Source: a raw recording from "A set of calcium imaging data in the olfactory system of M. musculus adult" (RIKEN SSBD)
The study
The authors use in vivo two-photon GCaMP imaging at several levels of the adult mouse olfactory system (sensory neuron cell bodies, their axon terminals in glomeruli, mitral/tufted cells) to compare activity during nasal airflow and during odors at several dilutions.

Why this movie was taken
It is one recording of that collection, a full field of the olfactory bulb in a living, tracheotomized mouse given cinnamaldehyde (1:1000, inferred from the file name). GCaMP3 reports calcium in mitral/tufted cells, probably their dendrites in glomeruli (inferred). Artificial sniffing, one cycle per 0.6 s (inferred). Both panels show the same 509 x 509 µm field, 1.99 µm per pixel. Left: fluorescence in gray. Right: dF/F against the mean of 48-53 s; black no change, red +30%, yellow +80%, white +150% or more, blue -25%, cyan -50%. 88 frames, 0.429 s apart, 3-frame running mean, from 39.9 to 77.3 s of an 81 s recording. Odor onset is not recorded; about 55 s is inferred, and the odor's end is unknown. No motion or bleaching correction; sniffs are not resolved, and fast flicker or banding may be aliasing.

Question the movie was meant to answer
Does mitral/tufted calcium fluorescence change around odor delivery, and if so where, when, in which direction and for how long?

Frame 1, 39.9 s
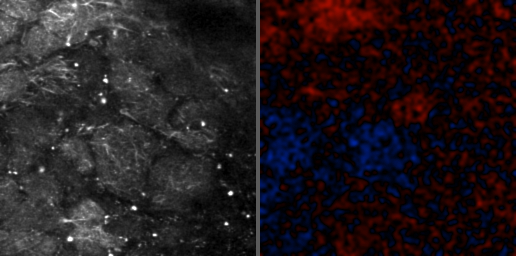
Mitral and tufted cells, the bulb's output neurons, send apical dendrites into glomeruli, where each tuft receives glutamate from sensory axons that share one odorant receptor. Here the glomeruli appear as rounded patches of neuropil, the largest roughly 120-140 µm across, with fine processes, probably tuft branches, running through them. The darker gaps between them probably hold unlabelled juxtaglomerular cells and vessels. GCaMP3 reports calcium that enters these dendrites as they depolarize and spike. In other work, local interneurons also inhibit the tufts and the sensory terminals, and odors can also reduce the glutamate reaching a glomerulus (PMC8059884), so an odor can raise calcium in some glomeruli and lower it in others. Airflow alone can drive some sensory neurons, so the artificial sniffs probably sustain part of the resting activity. Cinnamaldehyde will test how the population departs from that state.

About 15 s before the inferred odor onset, the network is not uniformly quiet. Compared with the later 48-53 s reference, calcium signal is about 5% lower in the large central glomerulus and in a neighbouring territory, but about 10% higher in the smaller glomerulus bordering it and in a distant dendrite-rich area. These glomerulus-sized differences suggest local fluctuations in ongoing activity. One moment cannot show how long they last, and drift in focus or bleaching could contribute. The fine speckle elsewhere is mostly noise.

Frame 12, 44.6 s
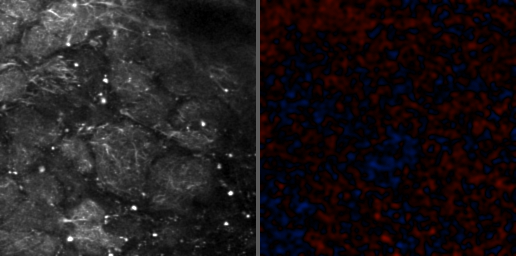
The mitral/tufted network stays near its resting state, with no sustained response in any glomerulus about 10 s before the inferred odor onset. The lower calcium signal in the large central glomerulus and its neighbouring territory at 39.9 s is gone by 40.8 s, while the higher signal in the distant dendrite-rich area fades over a little more than a second. These fluctuations are therefore brief, and slow drift or bleaching alone would not reverse the central dip that quickly.

A smaller glomerular area elsewhere dips weakly at 42.5-42.9 s and has largely recovered by 43.8 s, while the dendrite-rich area stays only faintly and intermittently above reference. The tufts may be receiving brief, airflow-driven input and local inhibition, with calcium rising and falling each sniff. However, 0.6 s sniffs sampled every 0.429 s would alias into a beat of about 1.5 s, so these changes cannot show which glomeruli are truly modulated. They set the flicker that an odor response must exceed in size and duration.

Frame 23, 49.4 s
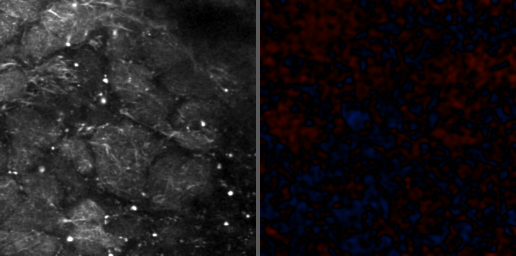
The mitral/tufted population is still at its airflow-driven baseline about 6 s before the inferred odor onset, with no glomerulus entering a sustained response. The large central glomerulus keeps fluctuating around rest. Its calcium signal is weakly low at 44.6 s, slightly above reference at 45.5 s, low again at 47.6 s and mostly recovered by 48.5 s.

With the dip at 39.9 s, these lows fall roughly 4.7 and 3.0 s apart, near multiples of the expected 1.5 s beat. That fits tufts whose calcium follows each sniff, but three weak dips cannot prove it; small tissue movements with breathing could produce a similar pattern. The dendrite-rich area also wavers, above reference at 46.3-47.6 s, below it in part at 48.5 s and faintly above again at 49.4 s, so it holds no steady elevation.

The last two time points lie inside the reference window, so their small deviations partly reflect that choice rather than a quieter network.

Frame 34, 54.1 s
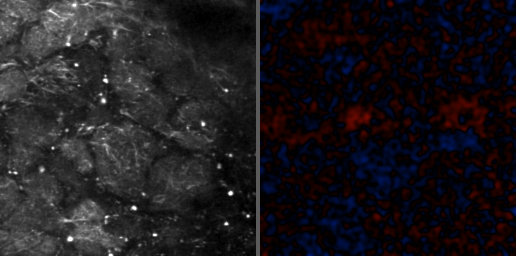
The mitral/tufted network remains near its airflow-driven baseline up to about 1 s before the inferred odor onset, with no response I would yet attribute to cinnamaldehyde. From 50.2 to 52.4 s, calcium deviations stay weak and change sign from place to place.

At 53.2 s, a patch about 50 µm wide beside the upper edge of the large central glomerulus rises by very roughly 20%, then is weaker at 54.1 s. It was slightly low at 49.4 s, so it swings both ways. Its dim baseline exaggerates the percentage, and the running mean could stretch one brief burst across both times.

By 54.1 s, a rounded glomerulus farther across the bulb is mildly elevated, while dendrites just beneath it remain low. Lateral inhibition could produce such opposition, but the elevated areas share the same scan rows, so sampling different sniff phases is at least as likely. Only persistence over several sniffs would mark an odor response.

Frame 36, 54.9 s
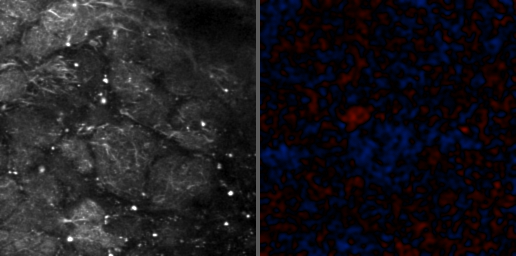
The patch of dendrites bordering the large central glomerulus now stays active while its surroundings return toward baseline, but I would not yet call this an odor response. Its calcium signal remains modestly raised through 54.9 s, whereas the rounded glomerulus farther across the bulb loses its elevation. That separation weakens my scan-phase explanation for the patch. I should also correct the single-burst idea: the averages at 53.2 and 54.9 s share no raw frames, so one very brief burst is unlikely, although slow GCaMP3 decay could contribute. Sensory input renewed over two or three sniffs is a possible source.

The rise began before the inferred 55 s onset, so it is either ongoing activity or a sign that odor arrived earlier than inferred. Meanwhile the central glomerulus dips weakly and more broadly at 54.9 s. Inhibition linked to the active patch is possible, but this glomerulus has dipped similarly before.

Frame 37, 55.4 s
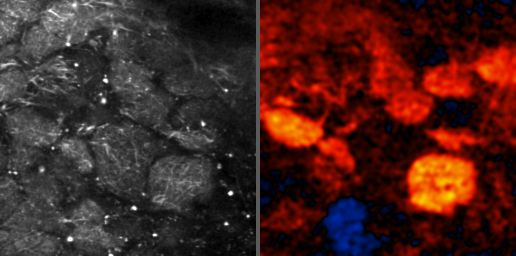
Mitral and tufted cells now respond strongly, and I would attribute this to cinnamaldehyde because it coincides with the inferred onset. Within one sampling step, tufts fill with calcium across several separate glomeruli. The large glomerulus adjoining the central one and a distant oval one each rise by about 50%, and several others by about 20-35%. The average at 54.9 s showed no response, so only the newest of the three frames averaged here can contain one, and the true jump is probably about three times larger.

Sharp glomerular borders suggest that sensory axons expressing cinnamaldehyde-sensitive receptors are exciting entire tufts. The central glomerulus rises only about 5%, so proximity does not determine recruitment.

Meanwhile, a resting-bright glomerulus falls by about 11%, again probably a larger drop spread by the average. Neighbouring tissue in the same scan rows rises slightly, and fixed specks hold position, so scan phase or movement is unlikely. The drop arrives as quickly as the excitation. Odor may be cutting the sensory input behind its tonic activity; in other work, suppressed mitral/tufted calcium was nearly always matched by suppressed glutamate input (PMC8059884). Interneurons recruited by active glomeruli could do the same.

The earlier patch is now among the weaker signals, so it probably reflected ongoing activity rather than early odor arrival.

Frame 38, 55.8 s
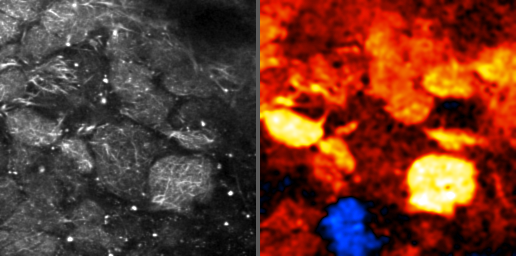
The cinnamaldehyde response deepens in both directions, and the glomeruli keep nearly the same ranking. Tufts in the distant oval glomerulus climb to roughly 125% above baseline and those in the large one adjoining the central glomerulus to about 115%, with several others at about 40-75%. Sensory axons carrying different receptors are probably driving their tufts with different strengths. Some of this climb may not be continued recruitment, because the running mean spreads an abrupt onset over three frames.

Weaker activity, around 40%, now fills a tangle of coarse dendrites beside the oval glomerulus and much of the neuropil between glomeruli, while small unresponsive gaps, possibly unlabelled cells or vessels, stay dark. The central glomerulus rises to about 16%, a weak response of its own or out-of-focus light.

The suppressed glomerulus falls further, to about 22% below baseline, and visibly dims. Its fall alongside the neighbours' rise would suit interneuron-mediated inhibition, but lost sensory drive would look the same.

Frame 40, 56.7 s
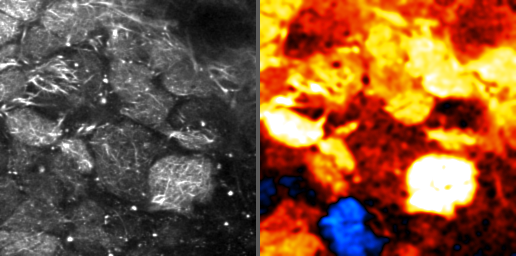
The mitral/tufted response is now diverging in time as well as strength. A cluster of adjoining glomeruli, separated from the large responder by a quiet, dim one, climbs from about 40-65% to roughly 50-115%, and a glomerulus in the corner of the field, beyond the suppressed one, climbs from 20% to 64%. The narrow glomerulus beside the large responder peaks near 56.2 s and then eases slightly. The running mean would have spread a single abrupt onset only until about 56.2 s, so the later rises reflect continued calcium accumulation. Sensory input there probably builds over successive sniffs, while the narrow glomerulus may adapt or be inhibited sooner.

The two strongest responders both sit at the dF/F display ceiling, which hides a difference between them: in the fluorescence itself the large one is still brightening, whereas the oval one has already begun to dim since 56.2 s.

The dim glomerulus rises by less than 10% beside strongly active neighbours, so recruitment remains selective and scattered light adds little there. The central glomerulus reaches about +20%. Suppression in the resting-bright glomerulus levels off near -26%, with a weaker dip in neuropil right beside it, possibly through shared inhibition or a shared loss of input.

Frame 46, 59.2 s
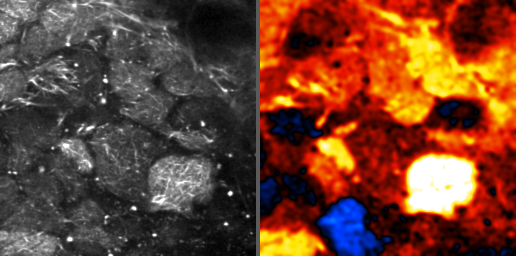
Mitral and tufted cells now follow separate response courses in different glomeruli. Tufts in the distant oval glomerulus, among the strongest at onset, drop to about 17% by 58.4 s and to just below baseline by 59.2 s. Bordering dendrites stay active, so focus loss is unlikely. The large responder stays at the display ceiling, but its fluorescence peaks near 57.5 s and has eased slightly by 59.2 s. The corner glomerulus beyond the suppressed one climbs later, to about +100% near 58.4 s, then begins to decline. Odor is therefore probably still present, and the oval glomerulus's collapse is local.

Its sensory neurons may adapt or enter depolarization block, or interneurons may inhibit their terminals or the tufts directly. The slight undershoot hints at inhibition or loss of tonic airflow drive, since calcium clearance alone should stop at baseline.

The adjoining cluster eases to roughly 40-80%, and the dim glomerulus is back near baseline. Suppression persists in the resting-bright glomerulus, so it outlasts the oval response and does not depend on it.

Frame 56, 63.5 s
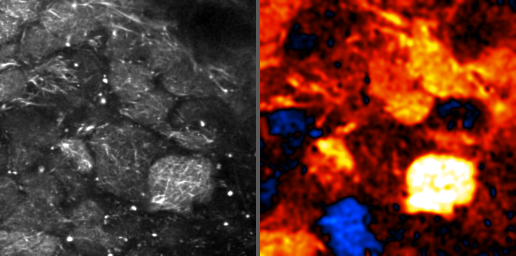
Mitral and tufted cells move from building the odor response to slowly winding it down, while suppression holds. Tufts in the corner glomerulus slip from about 87% to 57%, most of it by 61.4 s, and the coarse dendrites beside the oval glomerulus lose about half their signal. The large responder, falling since about 58 s behind the display ceiling, drops to around +140% and then steadies. A compact active area flanking the central glomerulus, away from the large responder, goes only from about 82% to 63%.

Two glomeruli run against the trend. One rounded member of the adjoining cluster falls to about 54% by 61.4 s and then climbs back to 63%. A small glomerulus between the oval and corner ones, unresponsive at onset, starts to rise near 62 s and reaches about +9%.

Such unequal courses argue against bleaching alone, and the slow fading suggests sensory adaptation or growing inhibition during continuing odor rather than odor removal, which should let GCaMP3 signals drop faster.

The oval glomerulus goes from a patchy dip to a fairly uniform one of about 6% by 61.4 s, then holds. The resting-bright glomerulus stays near -23% as excitation wanes, so its suppression does not track overall excitation closely. Sustained interneuron firing or lost sensory drive could maintain both.

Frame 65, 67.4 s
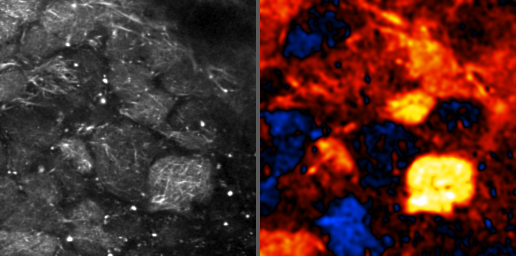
Mitral and tufted cells keep winding down slowly until about 67.0 s, then lose excitation faster in several glomeruli by 67.4 s. The compact area flanking the central glomerulus, which had held near 60-65%, drops to about 36%. The large responder falls from about 120% to 100%, clearly below the display ceiling, and most of the adjoining cluster also weakens, so excitatory drive is probably dropping, perhaps as odor delivery ends.

The rounded glomerulus in that cluster keeps climbing, from about 63% to nearly 80%, which argues against simple dimming of the whole field. Its input is probably building late, or being released from inhibition, while its neighbours' input fades.

Over the last step, the central glomerulus loses its weak excitation and goes negative in patches, and a dip of about 10% appears at the border of the distant dendrite-rich territory. The oval glomerulus is unchanged at about -6%. Lingering inhibition, no longer offset by weak excitation, could produce the new dips, although the central glomerulus dipped similarly before odor. The resting-bright glomerulus begins to lift, from about -23% to -18%, perhaps the first release from suppression. One late time point cannot establish odor offset.

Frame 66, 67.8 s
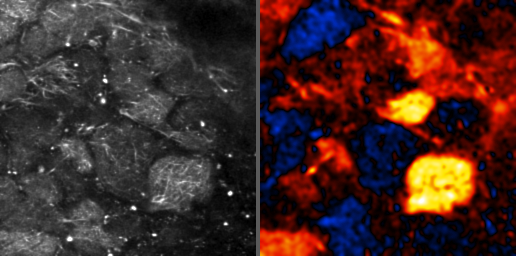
Mitral and tufted cells continue the faster wind-down seen at 67.4 s, and two resting-active regions now fall below their pre-odor baseline as the suppressed glomerulus recovers. The distant dendrite-rich territory, weakly excited through most of the odor response, goes from near zero to about -15% across a sharply outlined area, and the central glomerulus dips more evenly by about 5%. Calcium clearance alone should stop at baseline, so inhibition or weakened airflow drive probably carries them lower, although the central glomerulus also dipped before odor.

The compact flanking area eases to roughly 26% and the large responder to about 84%, while the rounded cluster glomerulus jumps from about 80% to 97%. Together with it, a thin straight process along its border with the central glomerulus begins to brighten, and so does a beaded process running to the small glomerulus. These are probably dendrites of tufted cells that gain input as others lose it. The resting-bright glomerulus lifts from about -18% to -10%. These opposite shifts argue against uniform dimming and fit odor ending, but adjacent averages share two raw frames and sniff aliasing remains possible, so persistence must decide.

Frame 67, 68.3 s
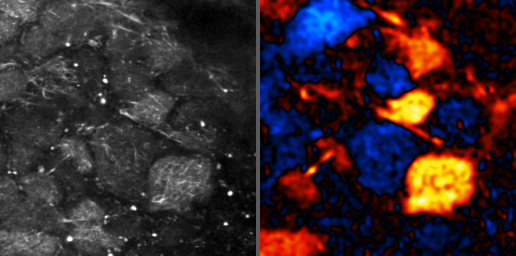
Mitral and tufted cells shed their weaker excitation, and opposite after-effects sharpen: one suppressed glomerulus is released while other tissue sinks below baseline. The resting-bright glomerulus returns from about -10% to near its pre-odor level, although the large responder remains strongly active near 70%. The large responder is therefore unlikely to be what suppressed it; another inhibitory source or recovering sensory drive seems likelier.

The distant dendrite-rich territory plunges to roughly -35%, far beyond any pre-odor dip, and its tufts visibly dim. A glomerulus between two active cluster members, near baseline a step ago, drops to about -14% throughout its outline, and the central glomerulus to about -10%. Weak excitation also fades in surrounding neuropil. This wave of inhibition, or of lost tonic drive, comes as excitation ends, so it does not simply mirror how strongly the bulb is being excited.

The rounded cluster glomerulus holds near 98%, and the thin process beside it keeps brightening. GCaMP3 decay alone should have lowered them, so their input continues or grows. Odor may be ending, with some tufted cells excited rather than released by its removal, but overlapping averages and less than one sniff-alias beat since 67.4 s leave this unproven.

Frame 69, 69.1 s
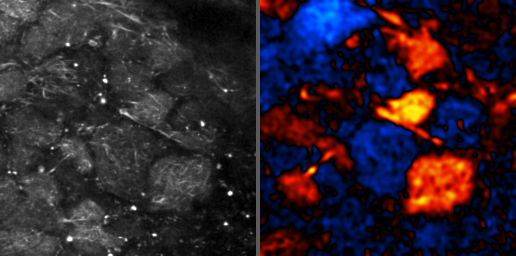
Mitral and tufted cells in the large responder now lose their odor excitation quickly, while the oval glomerulus, silent since its early collapse, switches back on. The large responder falls from about 72% to 54% at 68.7 s and 37% at 69.1 s, and its tufts visibly dim. The corner glomerulus also fades, to about 10%, and the rounded cluster glomerulus turns down to about 76%, so its late input is weakening too. This strengthens the case for odor ending.

The oval glomerulus stays slightly low at 68.3 s, is near baseline at 68.7 s, then rises to about +15% by 69.1 s. Release from interneuron inhibition could let tonic airflow input drive these tufts, perhaps with rebound firing, or its sensory neurons could be recovering from block as odor clears. Central-glomerulus tissue in the same scan rows stays low, which argues against simple banding, but sniff aliasing remains possible.

The thin process beside the rounded glomerulus still brightens, to about 55%, and the small glomerulus between the oval and corner ones reaches about +23%, so several elements gain calcium as the main response drains. The distant dendrite-rich territory remains near -33%, so recovery from suppression is local rather than synchronous.

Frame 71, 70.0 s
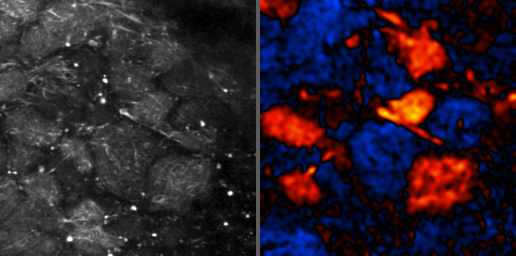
Mitral and tufted cells of the oval glomerulus now strengthen their second response, turning a silenced region into one of the more active ones. Its calcium signal climbs steadily from about +15% to +36%, filling the same sharp outline that lit at odor onset. Steady growth means calcium kept entering rather than decaying after one burst. Release from interneuron inhibition, recovery of its sensory neurons, or rebound firing is probably producing an off-response; in other work, mitral/tufted glomeruli in awake mice also show off-responses distinct from those during odor (PMC13066794). However, 0.9 s is shorter than the sniff-alias beat.

Tufts excited by odor keep losing calcium: the large responder falls to about 23% and the rounded cluster glomerulus to roughly 56%, though the process beside it holds near 55%. The corner glomerulus crosses from weak excitation to about -11%, while the distant dendrite-rich territory recovers from -33% to about -16%. These opposite crossings argue against uniform drift and fit the end of odor, with each glomerulus passing through its own after-effect; the central glomerulus stays low, near -10%.

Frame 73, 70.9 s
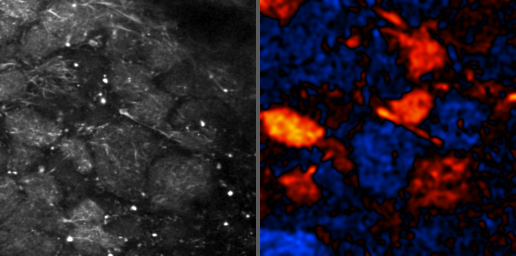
Mitral and tufted cells of the oval glomerulus are still building their off-response, while odor-excited tufts keep emptying of calcium. The oval glomerulus climbs from about 36% to 58% throughout its outline, making it the strongest broad signal. Its rise has now run for about 1.8 s, longer than the 1.5 s sniff-alias beat, so aliasing is a weaker explanation. Renewed depolarization after release from inhibition, or returning sensory input, is more likely.

The large responder falls to about 13%, leaving only scattered spots, possibly tuft branches that clear calcium more slowly. The rounded cluster glomerulus drops to roughly 35%. The thick end of the process beside it, which rose after the main response began to fall, is only now turning down, to near 47%. Its later rise and fall suggest a separate late input, probably to another tufted cell, rather than slow clearance of the same calcium.

The corner glomerulus sinks to about -20% as the distant dendrite-rich territory recovers toward -7%; the central glomerulus stays low. Inhibition or lost drive thus still persists locally.

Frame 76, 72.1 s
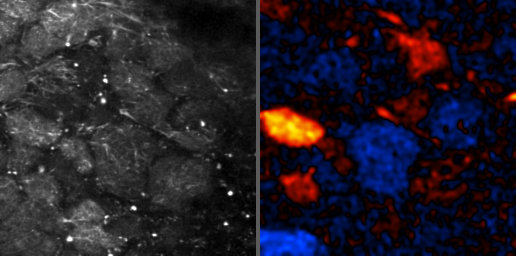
Mitral and tufted cells excited by cinnamaldehyde keep returning to rest, while those of the oval glomerulus near the top of their off-response. Their calcium rises only from about 58% to 71%, more slowly than before, so renewed depolarization and calcium clearance may be approaching balance.

The rounded cluster glomerulus falls steadily from roughly 35% to 10%. The thick process beside it drops to about 26%, keeping its lag. Another cluster glomerulus eases only from about 28% to 20%, so GCaMP3 decay alone cannot set both time courses; residual input probably supports the slower one. The large responder keeps only faint scattered spots, and the small glomerulus between the oval and corner ones stays near 18%.

The central glomerulus remains uniformly low, at about -12%. Its depression has outlasted the brief pre-odor dips and more than one sniff-alias beat, so I now favour a genuine after-effect, through lingering inhibition or reduced drive. The corner glomerulus reaches about -22%, whereas the distant dendrite-rich territory is back at baseline about 4 s after its plunge, so recovery remains local.

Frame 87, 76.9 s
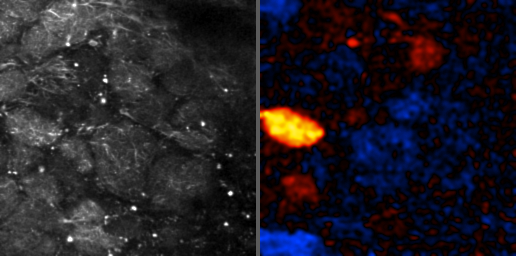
Mitral and tufted cells of the oval glomerulus now sustain their off-response, while most odor-excited tufts finish emptying or sink below baseline. The oval glomerulus levels off near 80%, about 8 s after its rise began. Because the large responder emptied within about 5 s, GCaMP3 would have decayed by now, so these tufts probably keep depolarizing. Returning airflow drive alone should only restore baseline, so lasting disinhibition, extra sensory input or persistent network excitation seems needed.

The rounded cluster glomerulus loses its last excitation by about 73.0-73.4 s, crosses below baseline by 73.9 s and remains near -11%. Its thick neighbouring process is still positive then, fading only by about 75 s, which fits its later drive. The other cluster glomerulus eases to about 14%, and the small glomerulus between the oval and corner ones to about 12%.

The central glomerulus is still mostly near -10% and slightly less low at the end, whereas the corner glomerulus stays near -21%. After-effects thus outlast the odor response on local schedules, probably set by each glomerulus's inhibition and sensory drive.

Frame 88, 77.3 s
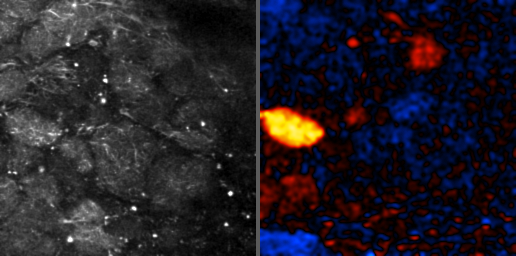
Mitral and tufted cells barely change over this last step, so the recording ends with the network still away from its pre-odor state. Tufts in the oval glomerulus hold near 80-90% above baseline with a sharp outline, while the corner glomerulus remains near -20%. The remaining cluster glomerulus stays modestly active at about 15-20%.

The central glomerulus looks patchier and closer to baseline, but this last image is noisier and its scan rows shift in opposite directions, lifting some regions and lowering the distant dendrite-rich area together. I would not read either change as recovery or renewed suppression.

Across the movie, cinnamaldehyde's inferred onset brings rapid excitation in many glomeruli and suppression in a few, followed by after-effects lasting many seconds. Differences in sensory drive and local inhibition could each explain this mix. Without a recorded odor end, "off-response" for the oval glomerulus remains an inference, though its rise follows the abrupt shift of most other glomeruli near 67.4-68.3 s by only about a second.

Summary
Mitral/tufted cells receive receptor-specific sensory input in glomeruli, while local interneurons can inhibit tufts and sensory terminals. Until about 55 s, GCaMP3 reports only weak, shifting calcium signals, with a beat near 1.5 s that matches the alias expected from sniff-locked activity. Between 54.9 and 55.4 s tufts in several glomeruli begin to fill with calcium abruptly, and a resting-bright glomerulus starts to fall just as fast, reaching about -26%. By 56.7 s about two thirds of the field is more than 20% above baseline, while only about 3% is more than 10% below it. The strongest responders exceed the display ceiling, which hides the large one's peak near 57.5 s. The oval glomerulus peaks at 56.2 s and is back at baseline by 59 s, although odor is probably still present. Excitation wanes unevenly until about 67 s.

Near 67.4-68.3 s the network shifts again within about a second. Most excitation drops and the resting-bright glomerulus recovers. A distant dendrite-rich territory plunges to about -35% and recovers by 72 s. A rounded glomerulus and a thin process beside it brighten. From about 69 s the oval glomerulus rises a second time, to about +80%, and stays there.

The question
Yes, mitral/tufted calcium changes around the inferred odor onset, in both directions. Increases are glomerulus-specific: the large responder is about +50% at 55.4 s, above +130% at 63.5 s, about +23% at 70.0 s and near baseline at 77.3 s. The resting-bright glomerulus is suppressed from 55.4 s until about 68 s. The corner glomerulus is excited at 63.5 s but about -20% at 77.3 s. The oval glomerulus responds twice, and its second response outlasts the recording.

Two other cinnamaldehyde trials of this same field show the same map and nearly the same times, so these are reproducible responses, not chance fluctuations. The patch active at 53-55 s does not recur before onset in them, so it was ongoing activity. The common shift near 67 s suggests that odor lasted about 12 s. Odor timing is still unrecorded, there is no air control, and sniffs are unresolved, so cause is answered only partly.

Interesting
1. The oval glomerulus responds, collapses and responds again, in all three trials. Its sensory neurons may enter depolarization block at high concentration and fire again as odor clears; feedback inhibition followed by release is an alternative. Off-responses and persistent after-activity are known in mitral/tufted glomeruli of awake mice (PMC13066794). I am confident of the sequence but not the mechanism. Image its sensory terminals across dilutions and odor durations, with recorded valve times.

2. Suppression comes in two forms: the resting-bright glomerulus falls throughout the odor response, whereas the distant dendrite-rich territory is weakly excited and falls only as excitation ends. In other work, suppressed mitral/tufted calcium was nearly always accompanied by suppressed glutamate input (PMC8059884), which favours reduced sensory drive, but inhibition is not excluded here. Image glutamate or sensory terminals, stop airflow, and block GABA receptors locally.

3. A small glomerulus between the oval and corner glomeruli ignores odor onset, creeps up from about 62 s to +9% at 63.5 s, peaks near +23% around 69-70 s and is about +11% at the end. Beaded and straight processes brighten beside it and beside the rounded glomerulus at the same late shift. This recurs in all three trials, so it is probably linked to odor and its removal; slow facilitation, late input or disinhibition could explain it. Vary odor duration to see whether the late peak moves with odor end.

